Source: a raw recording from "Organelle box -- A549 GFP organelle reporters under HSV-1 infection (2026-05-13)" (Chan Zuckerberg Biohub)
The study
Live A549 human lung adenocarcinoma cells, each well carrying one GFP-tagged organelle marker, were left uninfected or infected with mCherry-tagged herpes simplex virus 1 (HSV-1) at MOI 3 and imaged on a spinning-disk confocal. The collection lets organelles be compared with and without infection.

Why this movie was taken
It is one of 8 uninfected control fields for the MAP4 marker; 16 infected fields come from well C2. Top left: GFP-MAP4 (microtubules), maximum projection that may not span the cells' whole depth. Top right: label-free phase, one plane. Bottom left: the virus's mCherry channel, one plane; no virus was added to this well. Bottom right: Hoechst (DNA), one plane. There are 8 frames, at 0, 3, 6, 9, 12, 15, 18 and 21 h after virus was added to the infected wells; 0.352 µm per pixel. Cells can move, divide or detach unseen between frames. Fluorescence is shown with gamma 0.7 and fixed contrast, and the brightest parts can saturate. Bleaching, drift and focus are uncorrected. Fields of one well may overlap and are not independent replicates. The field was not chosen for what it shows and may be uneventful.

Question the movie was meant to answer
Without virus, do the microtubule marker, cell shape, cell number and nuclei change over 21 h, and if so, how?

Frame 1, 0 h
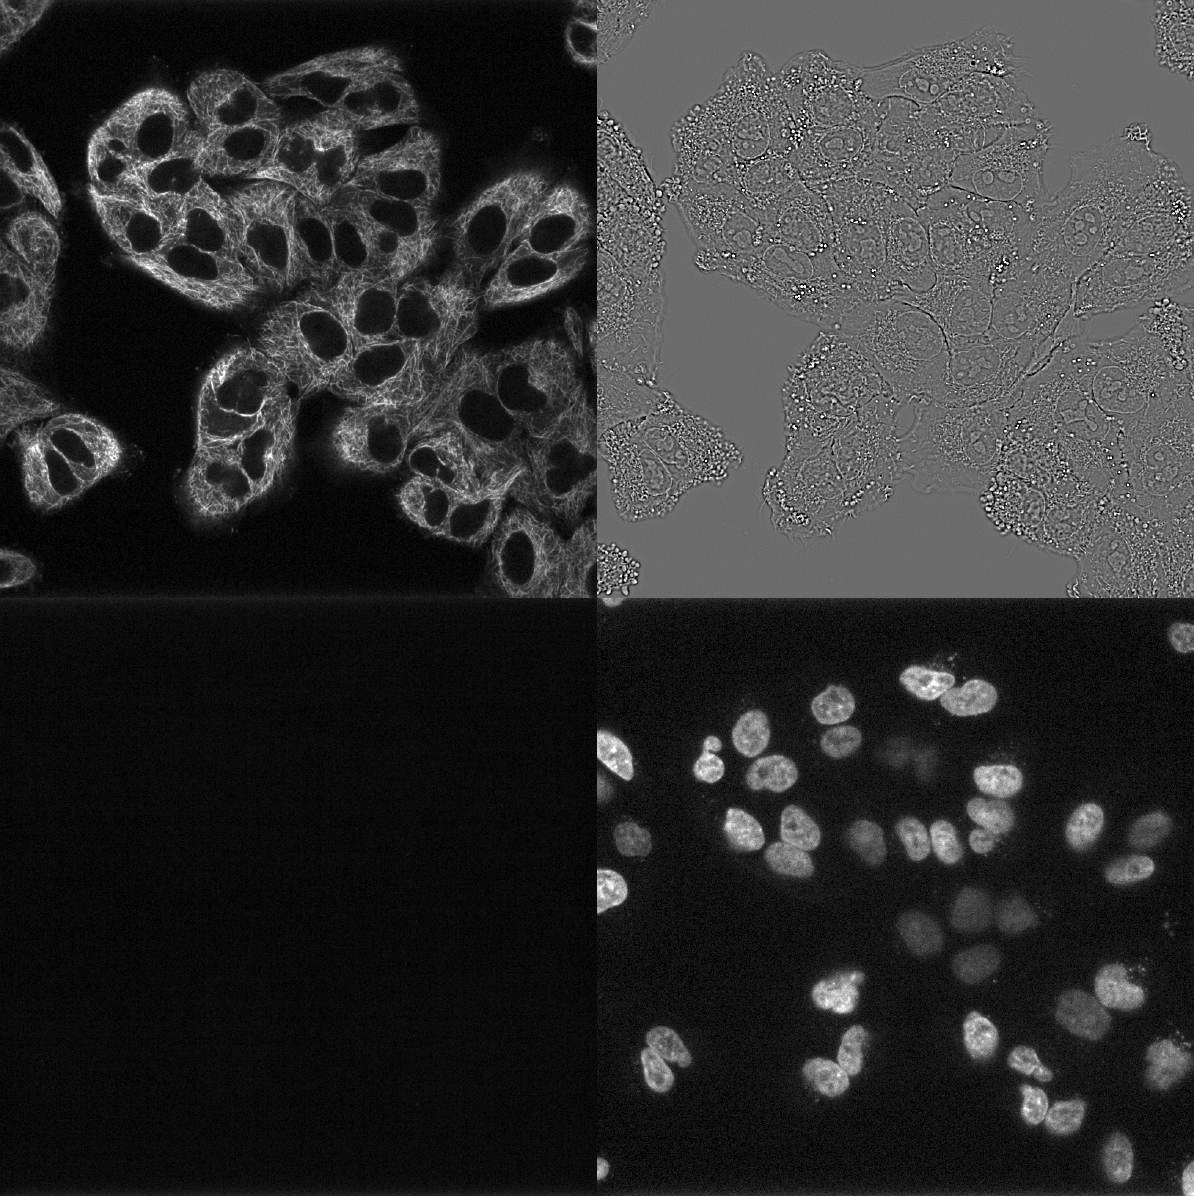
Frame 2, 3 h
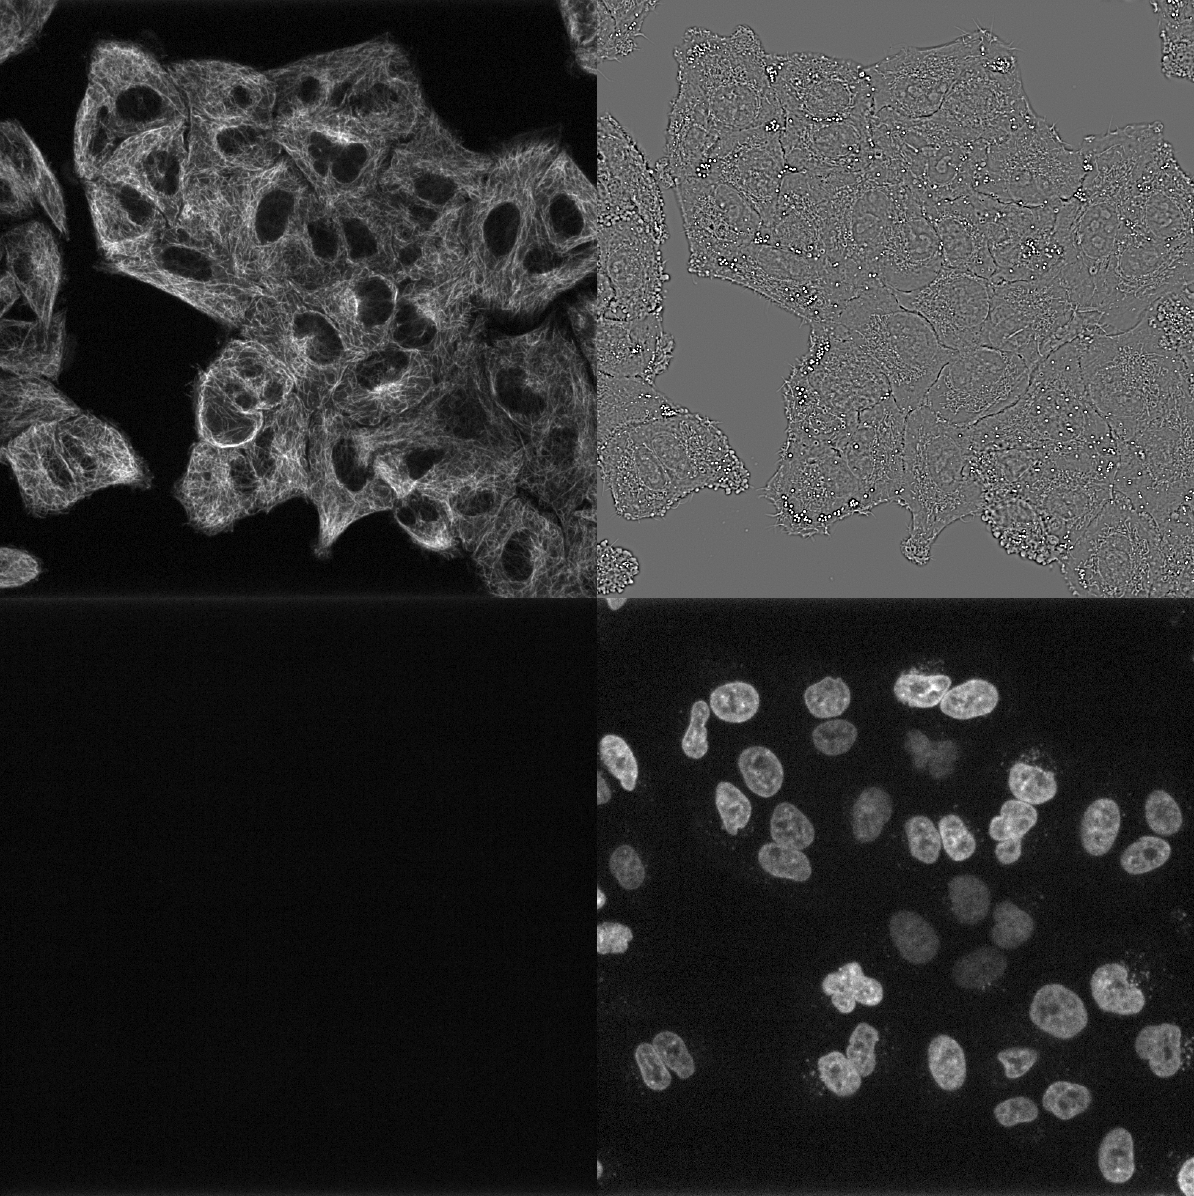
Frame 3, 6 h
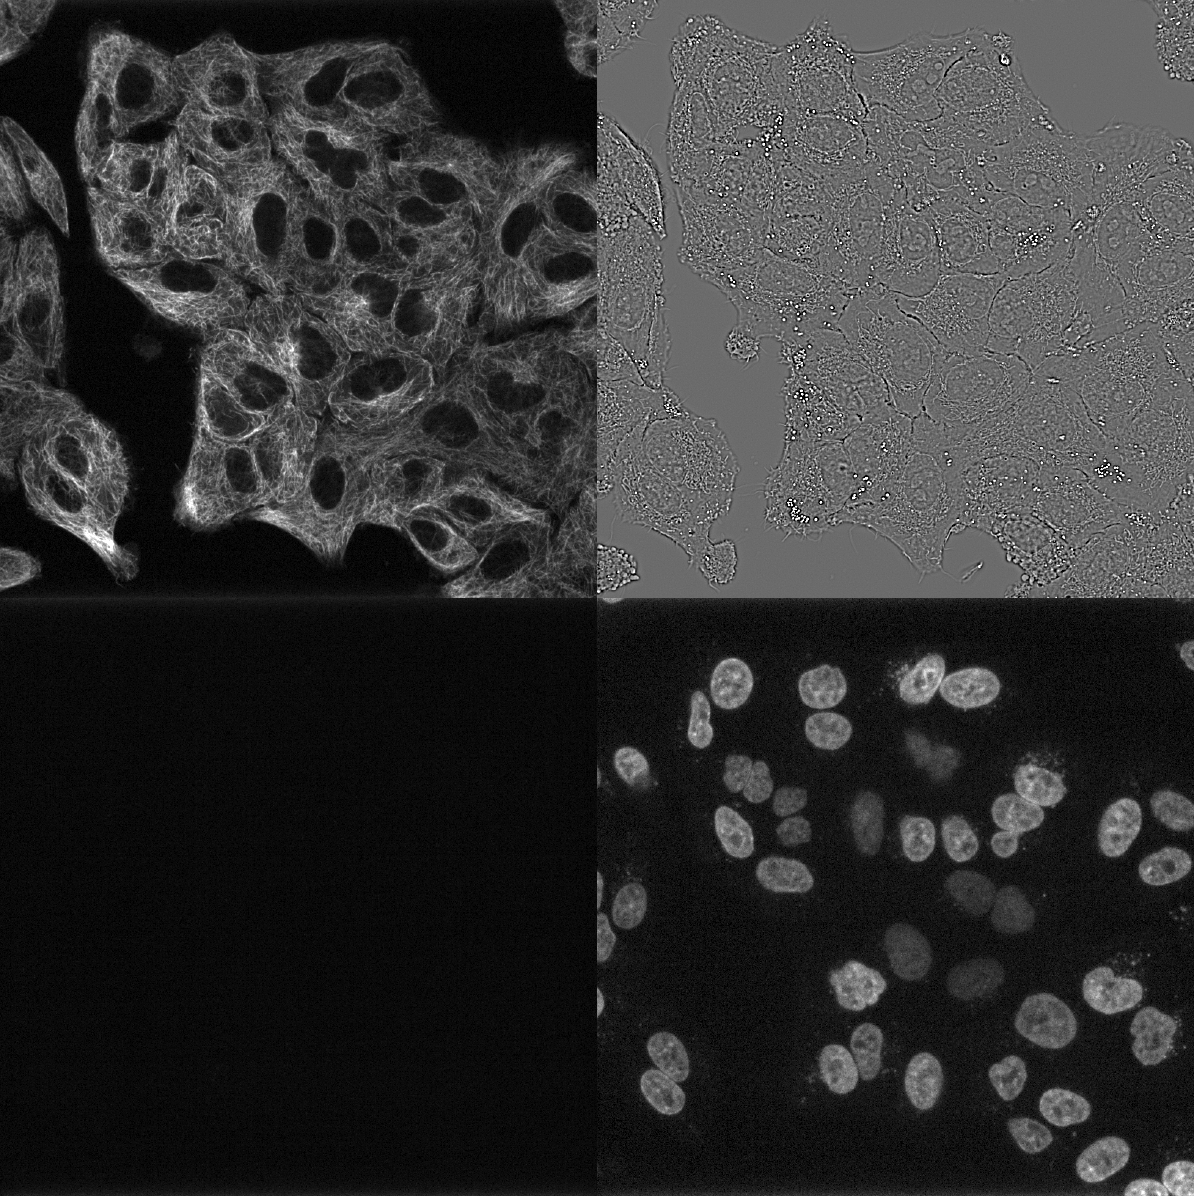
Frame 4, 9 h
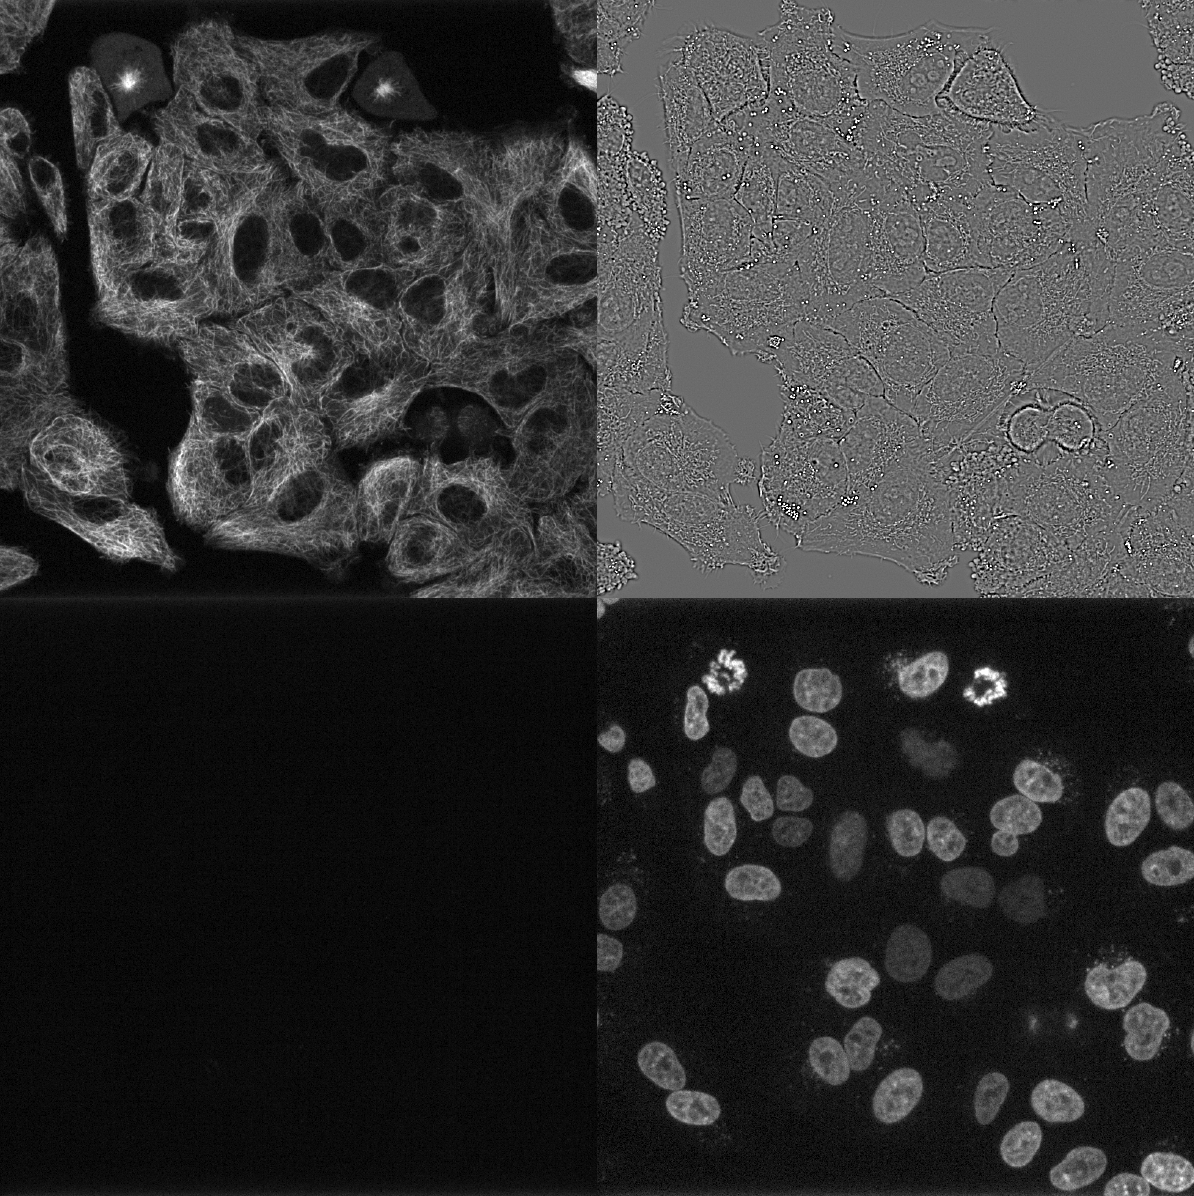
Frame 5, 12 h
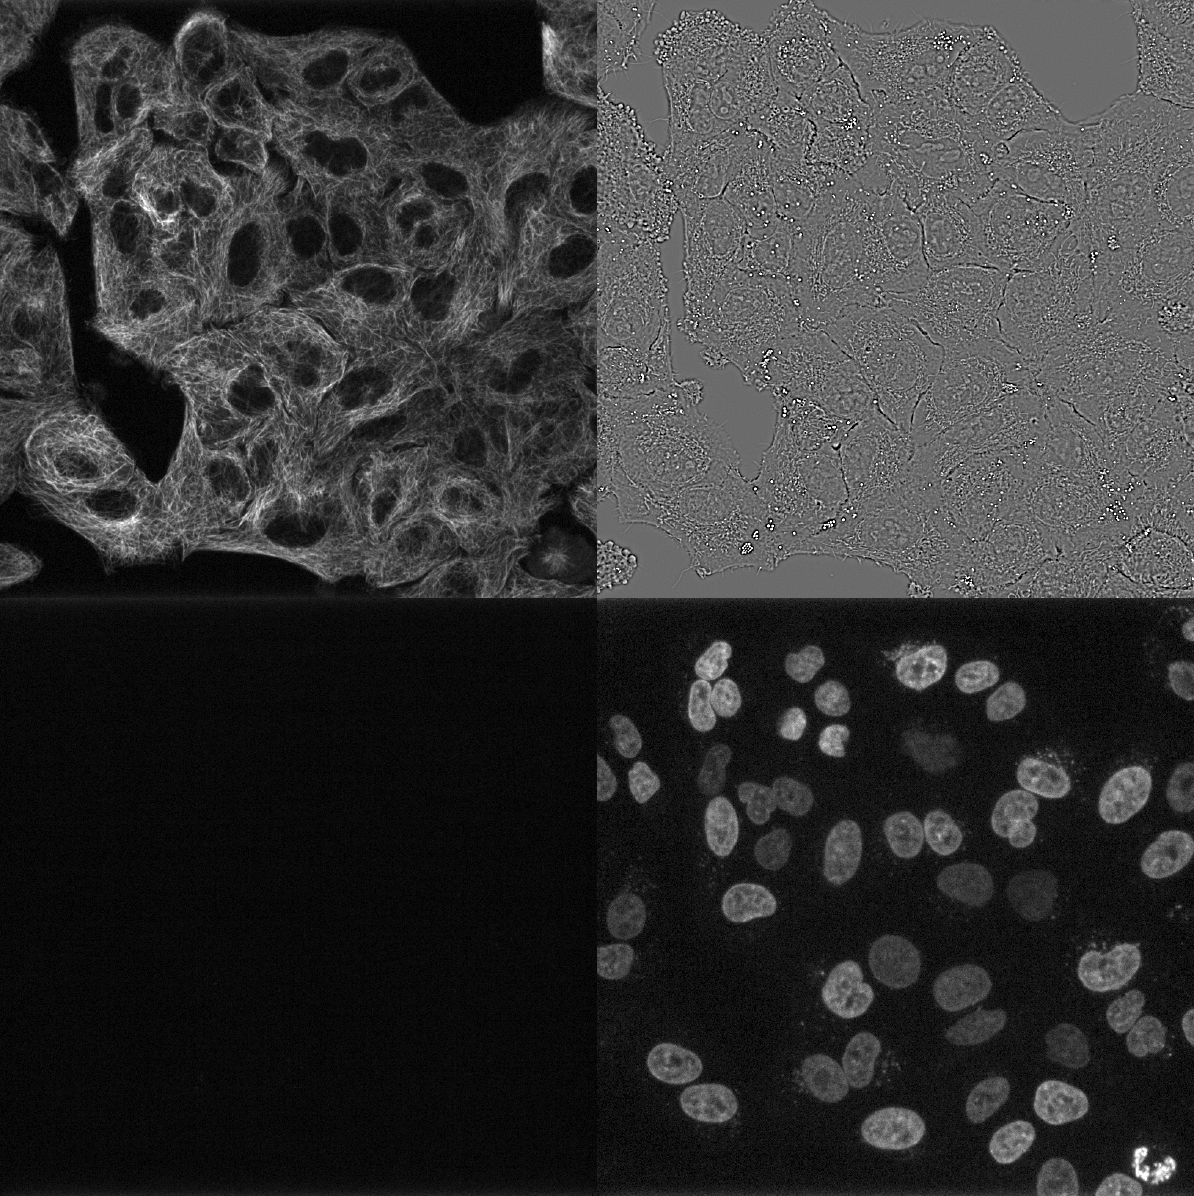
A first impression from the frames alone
Hoechst-poor nuclei that exclude MAP4 as strongly as bright neighbours, one of them apparently undivided for 21 h. Seen: the central group is much dimmer in Hoechst than its neighbours at 0 h, yet each nucleus makes a MAP4 void about as dark as those of bright nuclei. Nearer the upper edge, a dim lobed nucleus seems to stay in nearly the same place from 3 to 21 h, its void among the darkest in the field, while nearby nuclei are replaced by pairs. Inference: a deep void means the nucleus fills much of the MAP4 projection, so height alone explains its dimness less easily. This cross-channel comparison supports truly low dye content. Hoechst efflux through ABCG2 is known in other work on A549-derived side populations, but low permeability, different chromatin state or low ploidy are alternatives. The long-lived dim cell could also be a slow-cycling state. Dimness does not require arrest, because another dim central cell divided between 15 and 18 h.

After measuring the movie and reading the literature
Dim Hoechst nuclei: real low dye plus focus
Some uninfected lung cancer cells have DNA staining less than half as bright as their neighbours' for many hours; blur explains part of it in this field but not all of it in other fields, and uneven uptake or pumping-out of this dye is already well known in this cell line.

The decisive tests (Hoechst z-stacks, an efflux inhibitor, restaining of the same cells) cannot be run on this archive, so the cause of dimness is untested. The substitutes are edge blur and mitotic signal.

The sighting is largely right. At 0 h, 10 of 38 nuclei have less than half the median Hoechst, and the central four about 0.3 of it, with MAP4 voids as dark as those of bright nuclei. The kidney-shaped nucleus can be followed from 3 to 21 h and is never seen dividing in the sampled frames.

The inference from void depth fails. The field's void ratio doubles between 0 and 3 h, and the central four lose their dark voids while staying dim. The projection and the single Hoechst slice need not cover the same depth, so a projection can make a deep void over a nucleus that the Hoechst plane merely grazes. Edge blur, against bright nuclei digitally dimmed with matching noise, counts against the reader here: 23 of 58 dim nucleus-frames fall below the controls' 10th percentile, as do 8 of 18 in D_2_4, and the kidney nucleus is blurrier than every control until 12 h.

Low dye is supported mainly elsewhere. In D_2_5 only 1 of 26 and in D_2_8 only 4 of 40 dim nucleus-frames are that blurred. Two D_2_8 nuclei stay among the five dimmest in all eight frames while sharp. Both well-resolved mitoses with dim mothers are weak: 203 against 452-625 in four bright mitoses here, and an anaphase of 130 against 185 and 342 in D_2_5. Over 13 mitoses, signal follows the candidate mother's (rho 0.63-0.66); without this movie it is 11 mitoses and rho 0.59-0.62, p 0.055 and 0.04. Mothers were linked by proximity, slices are single, and one of the two dim mothers was only moderately dim (0.62 of the median). Rank persists over 3 h in all four control fields.

Dimness is not arrest: of the four central dim cells one was in metaphase, one gave a dim pair, and two probably divided (links by eye). Three dim nuclei (one here, two in D_2_8) were not seen to divide in 21 h, which is about one cell cycle (established knowledge).

Efflux is a reasonable but untested cause: A549 has a graded, changeable, ABCG2-linked Hoechst-low fraction (PMC5113006). Uneven dye access is a rival; the island-edge trend here does not repeat in D_2_5 or D_2_8. What is left as new is that the dimness can be followed in attached cells and into mitosis, in one well. The practical lesson is not to read this channel as DNA content. I score it low.

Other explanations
Focus/height alone: about 15% for the class, 30% for K. For: blur in this field and D_2_4; a telophase here sums to only 22 and 25 per pole, so chromosomes can leave the slice. Against: D_2_5 and D_2_8 focus tests and the dim resolved mitoses.
Position or crowding limiting dye access: about 25% as a contributor. For: Hoechst falls with distance from the island edge at 0-12 h here (rho -0.31 to -0.56), and dim nuclei cluster (Moran 0.12-0.27; p=0.109 at 9 h). Against: the edge trend is weak in D_2_4 and absent in D_2_5 and D_2_8.
Low ploidy: under 5%. At 0 h dim nuclei here are not smaller (1477 against 1422 px, p=0.58) and K is large; but dim nuclei are smaller in D_2_5 at 0 h (1092 against 1574, p=0.005).
Chromatin state: not testable here.
Slow-cycling state: about 15%. Three nuclei (K and two in D_2_8) show no division in 21 h, but that is about one cycle for this line (established knowledge), and 4 of 4 central dim cells divided or probably did.
K as a succession of cells: about 7%; weakest link 15-18 h (overlap 0.40).
Bleaching alone: cannot explain differences at 0 h.

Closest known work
PMC5113006 (opened by keyword passages), the nearest: A549 with Hoechst 33342, with and without the ABCG2 inhibitor fumitremorgin C. The Hoechst-low fraction was 18-20%, 6% by another instrument, 2% the day after passage; it tracked ABCG2, was not genetically distinct, and was described as a spectrum. Same: cell line and graded low staining. Differs: detached cells, inhibitor control, no position, lineage or mitosis. Left as new: only that dimness can be followed in attached cells for hours and into mitosis.
PMC2234429 (opened by keyword passages): sorts Hoechst-low A549 cells; no live imaging.
PMC11468280 (opened by keyword passages): long low-dose Hoechst imaging in other cells; passages read do not treat dim nuclei.
PMC1971566 and PMC2001896 (abstracts only): lower nuclear Hoechst in drug-resistant cells; staining differences between cell types.

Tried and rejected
Void depth as a height test: rejected; the field ratio doubles 0-3 h with no matching Hoechst change.
Hoechst against void depth over all nuclei: rho -0.18 to +0.44 here; +0.75 in D_2_4 at 0 h, i.e. dimmer nuclei had deeper voids.
Panel misalignment: best shift 0-3 px.
Island-edge effect as a rule: did not repeat.
Raw sharpness: replaced by the noise-matched test, then pooled over all frames.
Automatic spindle finder: missed visible mitoses; replaced by a Hoechst condensation finder checked by eye.
Two dim D_2_5 'metaphases' at 15 h proved to be the two plates of one anaphase and are counted once.
First D_2_8 track was offset in early frames; corrected in a check.
Could not be run: z-stacks, inhibitor, restaining.

